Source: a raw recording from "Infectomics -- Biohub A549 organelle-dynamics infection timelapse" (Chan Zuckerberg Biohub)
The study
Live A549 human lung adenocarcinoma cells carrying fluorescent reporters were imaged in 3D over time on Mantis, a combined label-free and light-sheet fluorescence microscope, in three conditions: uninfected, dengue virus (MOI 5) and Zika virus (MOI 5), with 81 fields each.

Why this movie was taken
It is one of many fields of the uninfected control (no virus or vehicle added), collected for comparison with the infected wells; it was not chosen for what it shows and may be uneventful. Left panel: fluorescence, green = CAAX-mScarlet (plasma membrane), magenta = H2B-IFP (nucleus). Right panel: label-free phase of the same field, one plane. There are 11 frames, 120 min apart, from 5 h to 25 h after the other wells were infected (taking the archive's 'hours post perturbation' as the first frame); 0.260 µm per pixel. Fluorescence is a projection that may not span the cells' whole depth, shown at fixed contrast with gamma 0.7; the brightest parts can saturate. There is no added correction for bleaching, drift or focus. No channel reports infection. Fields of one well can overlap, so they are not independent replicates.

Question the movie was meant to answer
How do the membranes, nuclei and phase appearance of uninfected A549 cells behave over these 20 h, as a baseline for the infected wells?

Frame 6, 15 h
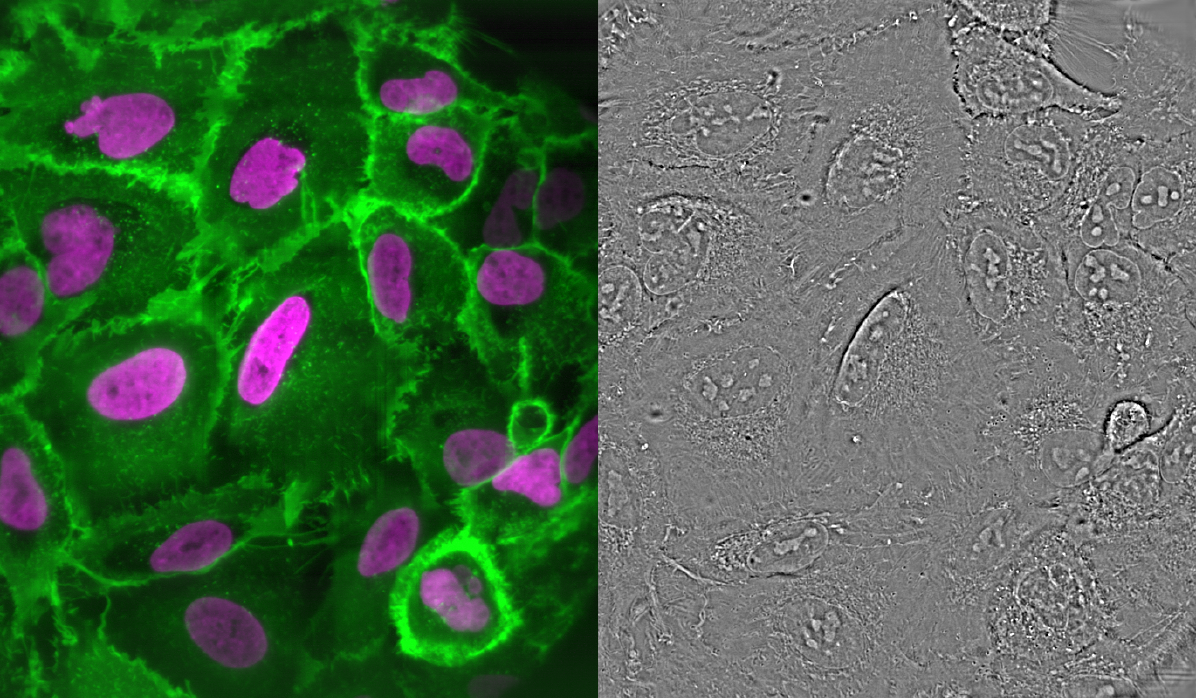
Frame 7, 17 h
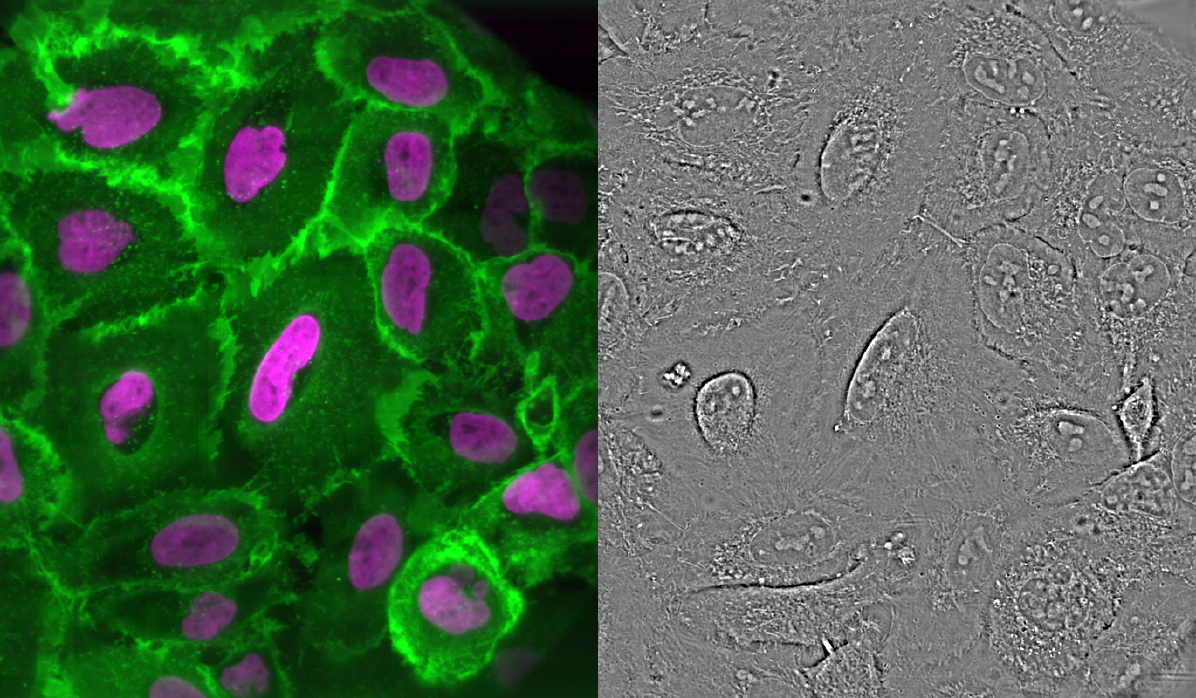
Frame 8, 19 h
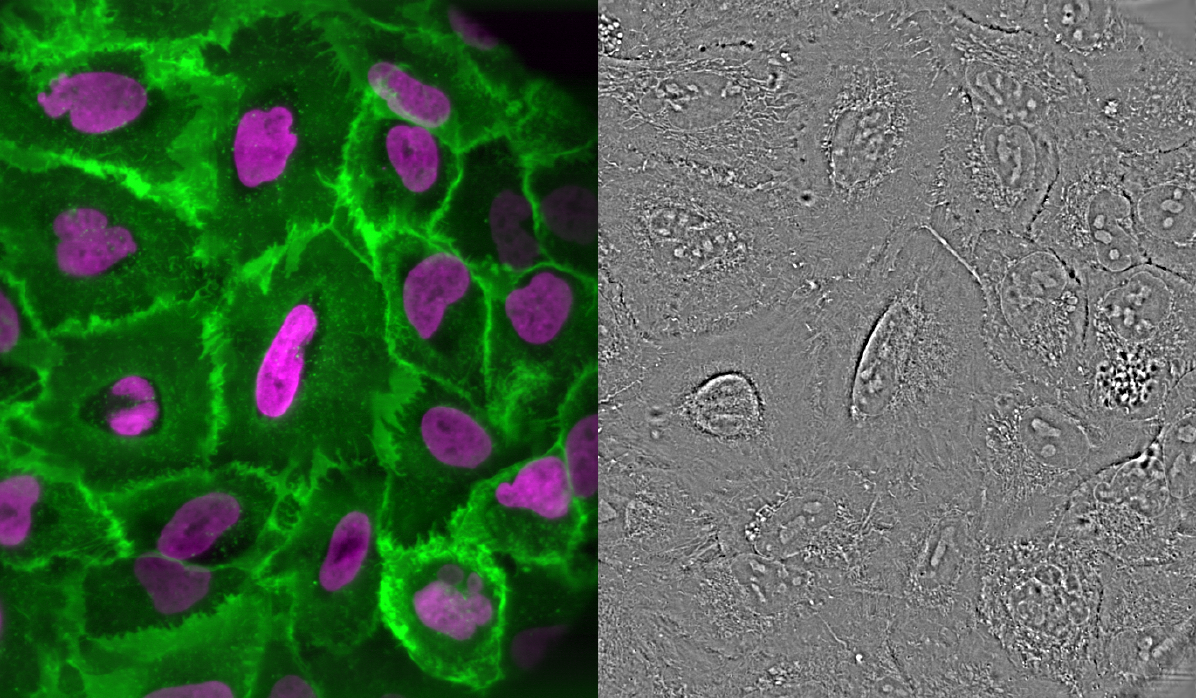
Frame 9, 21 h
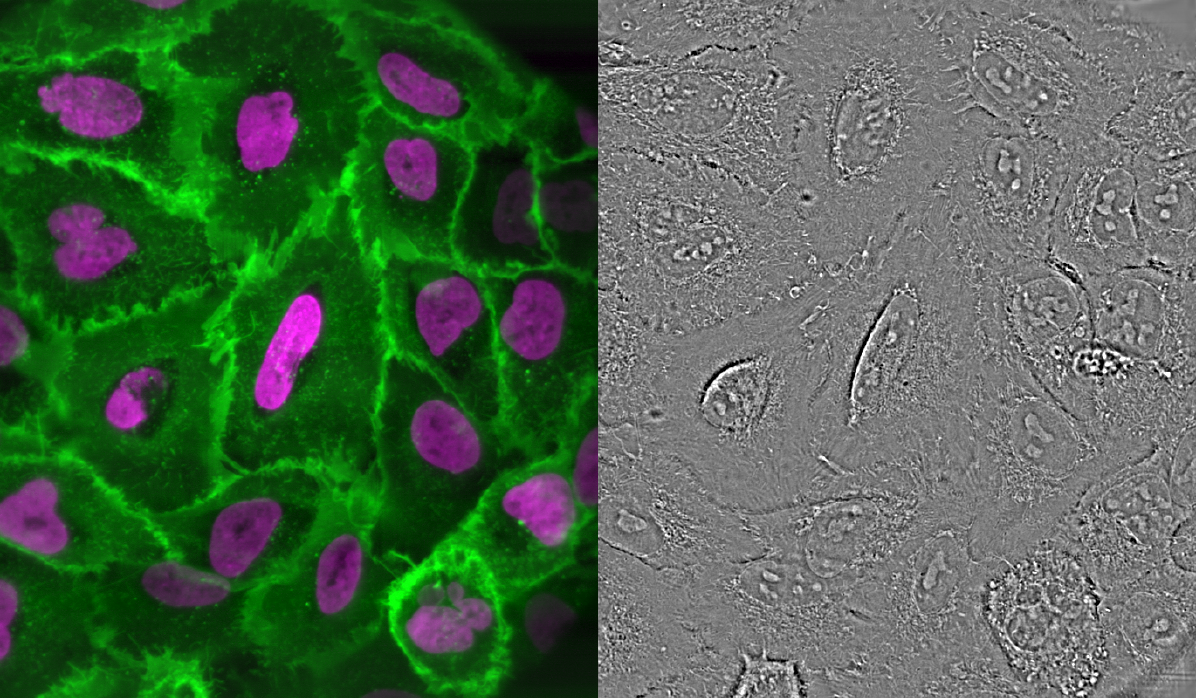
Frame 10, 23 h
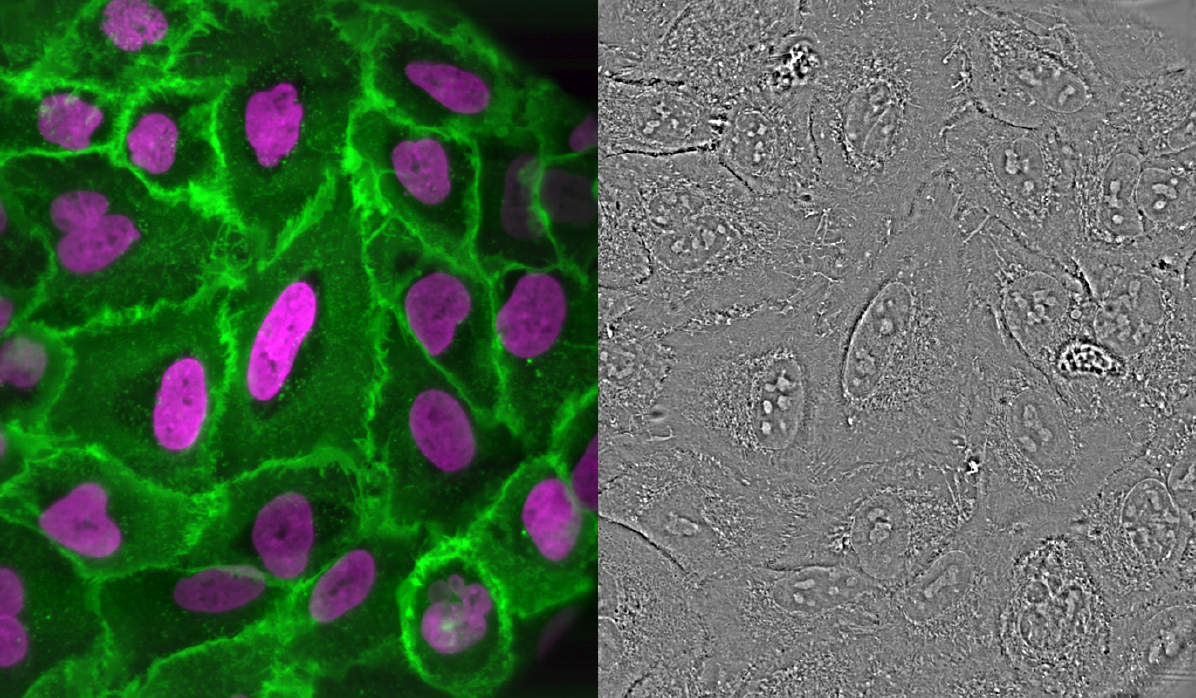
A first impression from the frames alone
Interphase nucleus compacts, seems to fold, then re-expands over about 6-8 h in a cell that stays flat. Seen: the large smooth H2B oval at 15 h becomes a small, sharply refractile body at 17 h. At 19 h it has two unequal H2B lobes across a cleft, at 21 h it is notched and unevenly filled, and at 23 h it is a smooth bright oval with nucleoli. No rounding, chromosome-like condensation or furrow appears at the sampled times. Established: a nuclear envelope released from tension can wrinkle at constant volume. Inference: perinuclear actin tension dropped and returned, or a neighbour pressed on the nucleus. A reversible, hours-long collapse in an uninfected cell is not explained by the background, and a single time point could be mistaken for pyknosis or viral damage.

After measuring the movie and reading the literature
A flat cell's nucleus bunches up, then reopens
In one uninfected lung cancer cell that stayed spread, the visible nucleus shrank to about a third of its area and looked cleft in three images taken over four hours, then opened again to a smooth oval, probably because it became taller and dented and part of it left the imaged depth, not because it lost material.

Two limits come first. Height and volume, the tests that would settle this, cannot be measured from a projection. And the full cycle was seen in 1 nucleus, in 1 of 6 movies; 2 of the 5 other movies show only a partial form.

What is seen is clear. In a flat uninfected A549 cell the visible H2B area is 363 µm² at 15 h, 150, 128 and 122 µm² at 17, 19 and 21 h, and 276 µm² at 23 h, with a cleft in the three middle images and a smooth outline again afterwards. A neighbouring nucleus stayed near 280-340 µm² and the field's H2B level was steady, so this is not a field-wide focus or exposure jump. There is one nucleus throughout, with several nucleoli before and after.

The word 'compacts' does not hold: H2B brightness inside the mask fell instead of rising. The phase image changes in the same frames, with a domed body, organelles beside the chromatin and a strong edge. The best reading is a nucleus that became taller and dented and then flattened. Part of the loss in area is probably the projection. At matched distances, H2B haze inside the membrane-poor pocket is about 1.5-2 times that outside at 17-21 h, and the order reverses at 23-25 h. This suggests chromatin out of focus or outside the projected depth, so the 65-73% fall in integrated signal is not a loss of chromatin.

Several measurements weaken the reading. A flat neighbour has a similar refractile edge. The membrane-poor pocket exists before the event and is largest after it. Integrated H2B did not return fully. The agreement with an equal-volume sphere rests on an assumed height.

Partial forms include one nucleus in field_B_2_003002 that opens from half-filled to oval, one in field_B_2_005002 that is notched at 17-19 h, smooth at 21 h and divided by 23 h, and one more in the main movie. Another in field_B_2_005002 looks half-filled shortly before dividing. Reversed mitotic entry is therefore possible here, but nucleoli are visible at 17 and 21 h and no division follows by 25 h. The automatic search missed the target and gives no rate.

The cause is untested; no actin, lamin or LINC reporter exists and frames are 2 h apart. The record has no paper. PMC13650492, opened in passages, already reports reversible nuclear rounding with folds in epithelial cells, including untreated ones. What remains is one example in a spread A549 cell, and a caution against calling such a nucleus pyknotic from a single time point.

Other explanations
1) Projection alone (nucleus of unchanged shape tilted or lifted): about 15% alone, and probable (about 65%) as a contributor to the size of the fall. For: 65-73% fall in integrated H2B, haze in the pocket. Against: phase shows a changed body and fold-like lines; field steady. 2) Reversed mitotic entry: about 8%, and can overlap with the main reading. For: nucleus grew from 237 to 363 µm² before the event; in field_B_2_005002 2 nuclei look notched or half-filled in the hours before dividing. Against: nucleoli at 17 and 21 h, no visible condensation, no division by 25 h. 3) Neighbour pressing on it: about 3%; none seen. 4) Cell swap or hidden division: about 2%; continuous outline, single nucleus, several nucleoli before and after. 5) Pyknosis: under 2%; recovery with nucleoli. Light damage as the trigger cannot be tested.

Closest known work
Nearest: PMC13650492 (opened, passages only). Same: nuclear folds in human epithelial cells appear as nuclei round up, with height up, volume nearly unchanged and cross-section down, and reverse, also transiently in untreated low-density MCF10A. Different: there folding follows cell rounding or neighbour compression and was shown in 3D with lamin B1 in other cell lines. Left as new: one A549 example in a cell that stays spread, with a deep cleft, without 3D proof. PMC12910434 (opened, passages only): tall wrinkled and flat smooth nuclei with equal volume and area in endothelium; not a single-cell reversal. PMC10576810 (opened, passages only): disorganised actin cap with taller, spherical nuclei in MET-driven cancer cells; a lasting state. PMC10338514 (opened, passages only): reversible inward fluctuations in late G2 and prophase. PMC10308086, PMC8730821, PMC7262599: not opened, search results only.

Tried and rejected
Field-wide focus, exposure or bleaching (neighbour and field median steady); saturation; cell swap and division. True compaction (mean H2B falls). Refractile rim and CAAX-poor pocket as specific markers of the event (both occur without it). Automatic rates (tracking unreliable). Automatic cell outline at 11-17 h failed. The one Zika movie opened was viewed whole and is not a comparison of conditions; dengue was not opened.

